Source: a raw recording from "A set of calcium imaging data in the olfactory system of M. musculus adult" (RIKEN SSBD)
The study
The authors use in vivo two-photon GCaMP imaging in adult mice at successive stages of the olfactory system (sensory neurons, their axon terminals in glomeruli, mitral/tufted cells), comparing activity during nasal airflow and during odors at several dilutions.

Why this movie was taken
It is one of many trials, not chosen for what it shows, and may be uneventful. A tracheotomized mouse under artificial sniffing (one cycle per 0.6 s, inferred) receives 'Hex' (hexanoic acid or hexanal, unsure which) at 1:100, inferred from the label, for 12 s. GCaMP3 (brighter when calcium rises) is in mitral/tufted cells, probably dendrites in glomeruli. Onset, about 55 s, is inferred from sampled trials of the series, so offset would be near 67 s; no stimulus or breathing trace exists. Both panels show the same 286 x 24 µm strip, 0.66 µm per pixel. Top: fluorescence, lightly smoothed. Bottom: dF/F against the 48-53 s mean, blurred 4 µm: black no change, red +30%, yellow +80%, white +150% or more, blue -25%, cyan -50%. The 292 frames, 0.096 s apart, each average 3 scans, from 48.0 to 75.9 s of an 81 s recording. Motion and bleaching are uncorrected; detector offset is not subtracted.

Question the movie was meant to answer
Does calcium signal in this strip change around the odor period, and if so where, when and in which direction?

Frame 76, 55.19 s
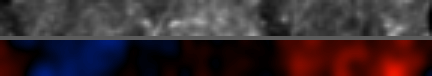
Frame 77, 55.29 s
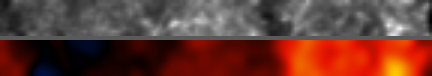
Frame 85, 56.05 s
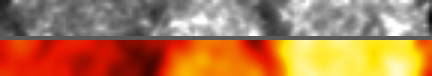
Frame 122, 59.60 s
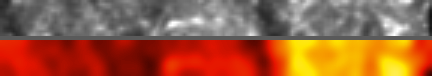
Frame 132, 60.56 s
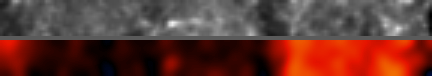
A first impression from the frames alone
Odor delays the weakly responding farthest territory within the sniff, although it led under air alone. Seen: before odor this territory peaked slightly ahead of the others (averaged over sniffs). At 55.19-55.29 s it is still at or below baseline while tufts beyond the gap are already rising to 30-50%, and it reaches 20-30% only on the second pulse. The earlier measurements put its odor-period peak about 0.1 s later in the sniff, with a return toward its earlier phase afterward, also in three other trials. Inference: air and odor may reach these tufts through different routes, such as a fast mechanical response and a slower weak-affinity or polysynaptic odor response. Phase could then tell odor from air even where amplitude is small. A larger GCaMP3 transient may also peak later, and the shift is only about one frame.

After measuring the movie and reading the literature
Odor retimes one glomerulus's sniff-locked rhythm
When a smell is added to rhythmic airflow through a mouse's nose, one patch of brain tissue that pulsed about 70 ms before its neighbour under air alone pulses about 0.1 s later in each sniff, and moves most or all of the way back when the smell stops.

The tests that would settle this finding could not be run: no airflow trace, unaveraged scans, other dilution or no-odor trial was available, and the four trials sample one territory in one field. The claim is therefore about this territory only.

Mitral/tufted dendrites here pulse with each pump cycle before any odor. The left territory peaks 66-88 ms ahead of the central tufts under air. In 4 of 4 trials odor moves its peak later, by 81-123 ms across methods, and all 12 sub-region tests reach the permutation floor, p=0.0002. False boundaries placed inside an epoch give at most 37 ms. Afterwards the peak returns to within 4-27 ms of its old time, incompletely in trial 11.

Size does not explain it. Odor sniffs no larger than the largest air sniffs still peak 94-120 ms later in all four trials. A pump jump is unlikely because central peak phase changed significantly in none of eight tests. Haze from bright neighbours would add late signal, but subtracting it leaves 103-155 ms. Motion is below 0.06 px once two failed registrations are excluded, and half of the frames or the raw grey values give the same result. Averaging three scans treats all epochs alike; it limits precision but cannot alone create an odor-only shift.

Some measurements narrow the report. The right-hand tufts also shift, by 24-81 ms, so retiming is not unique to the left. Central steepest rise moves by up to 54 ms, and background subtraction turns the centre slightly earlier in three trials. The first-pulse delay is unsupported in 4 of 4: half-rise trails the centre by 8-38 ms, and the blue-to-black start in this movie reflects a deeper trough and smaller pulse. In the other three trials the territory is not weak. 'Delay' is best stated as loss of a lead.

Seen is an odor-dependent, reversible phase shift. Untested is its cause. A later odor drive added to an air drive, replacement of one by the other, or inhibition of the early part all fit; weak affinity and polysynaptic routes have no evidence here.

The nearest paper opened, PMC7378796, reports odor-evoked phase advance in putative mitral cells while putative tufted cells keep their timing. Delay in a pump-driven territory is what remains beyond it. The likely source, Iwata and colleagues 2017, was not readable, but its title and a later summary claim mechanosensory phase coding of odor identity. This is a repeatable example of a known principle.

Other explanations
1. Larger transients peak later. For: within odor r(amplitude, phase) is 0.45-0.51 in 3 of 4 trials (-0.11 in the fourth); far phase moves back by 34 ms in main as pulses shrink. Against: matched-amplitude difference 94-120 ms in 4 of 4; before odor larger pulses peak earlier in 3 of 4 (r -0.57 to -0.79; +0.14 in main), a check. Raised mean calcium could still slow kinetics; not testable. 0.06.
2. Pump jump at valve opening. Against: centre peak phase steady, far returns near its old clock. A common delay of up to about 30 ms cannot be excluded. As main cause 0.02.
3. Motion. Cyclic displacement is at most 0.056 px without two failed registrations (frame 89 main, 56 trial 11), checks. 0.01.
4. Out-of-focus light from late, bright neighbours. Subtracting gap, dim band or left-edge signal gives 103-155 ms, not less. Needed extra amplitude is 1.05-1.45 of the right's odor increment; the gap receives 0.27-0.38. 0.03. After subtraction centre becomes slightly EARLIER in odor in 3 of 4 (to -25 ms), so centre's 'no shift' is itself sensitive to background.
5. Processing. Half of the frames give 96-122 ms; raw grey without gamma inversion 100-118. The three-scan average and blur are the same in all epochs and cannot by themselves make an odor-only shift, but limit its fine timing.
6. Mechanism: sum, replacement, or inhibition of an early part. Subtracting the air vector leaves a component 175-205 ms after it, drifting 12-26 ms later as it shrinks. Undecided; later odor arrival or transduction also fits.

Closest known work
PMC7378796 (sections opened) is the nearest paper opened. Same: odor changes the sniff phase of one class of bulb output while another keeps it. Putative mitral cells go from 268.6 to 206.7 ms after inhalation onset, n=21 cell-odor pairs; putative tufted cells 150 to 160 ms, not significant, n=34. Differs: advance rather than delay, membrane recordings, natural breathing, cell types rather than territories. Left as new against it: a delay, in one territory's dendritic calcium, under a pump.

PMC12506969 (passages opened): cites Iwata 2017 for glomerulus-specific phase coding; own data on airflow discrimination.

PMC13116878 (passages opened): cites Iwata 2017 for airflow responses in about half of the glomeruli's sensory axons and 80% at mitral dendrites; no odor phase shift in those passages.

PMC6597857 (passages opened): artificial inhalation and two-photon imaging; clean-air responses too rare for latency comparison.

PMC8059884 and PMC8578712 (abstracts only): diverse inhalation-linked glutamate timing, not air versus odor phase.

Iwata 2017 (no PMC id, not opened): likely source.

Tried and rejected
A large first-pulse delay (0 of 4 trials). Transient size, pump jump, motion, haze and display gamma as main causes. No duplicate frames; saturation at most 0.22% of pixels. My first draft gave the steepest-rise shift as 98-134 ms; the values in a check are 100-148. It also left out the right-hand shift and the centre's rise-time changes. Absolute dF/F is not recoverable from the 8-bit grey panel; amplitudes are relative.

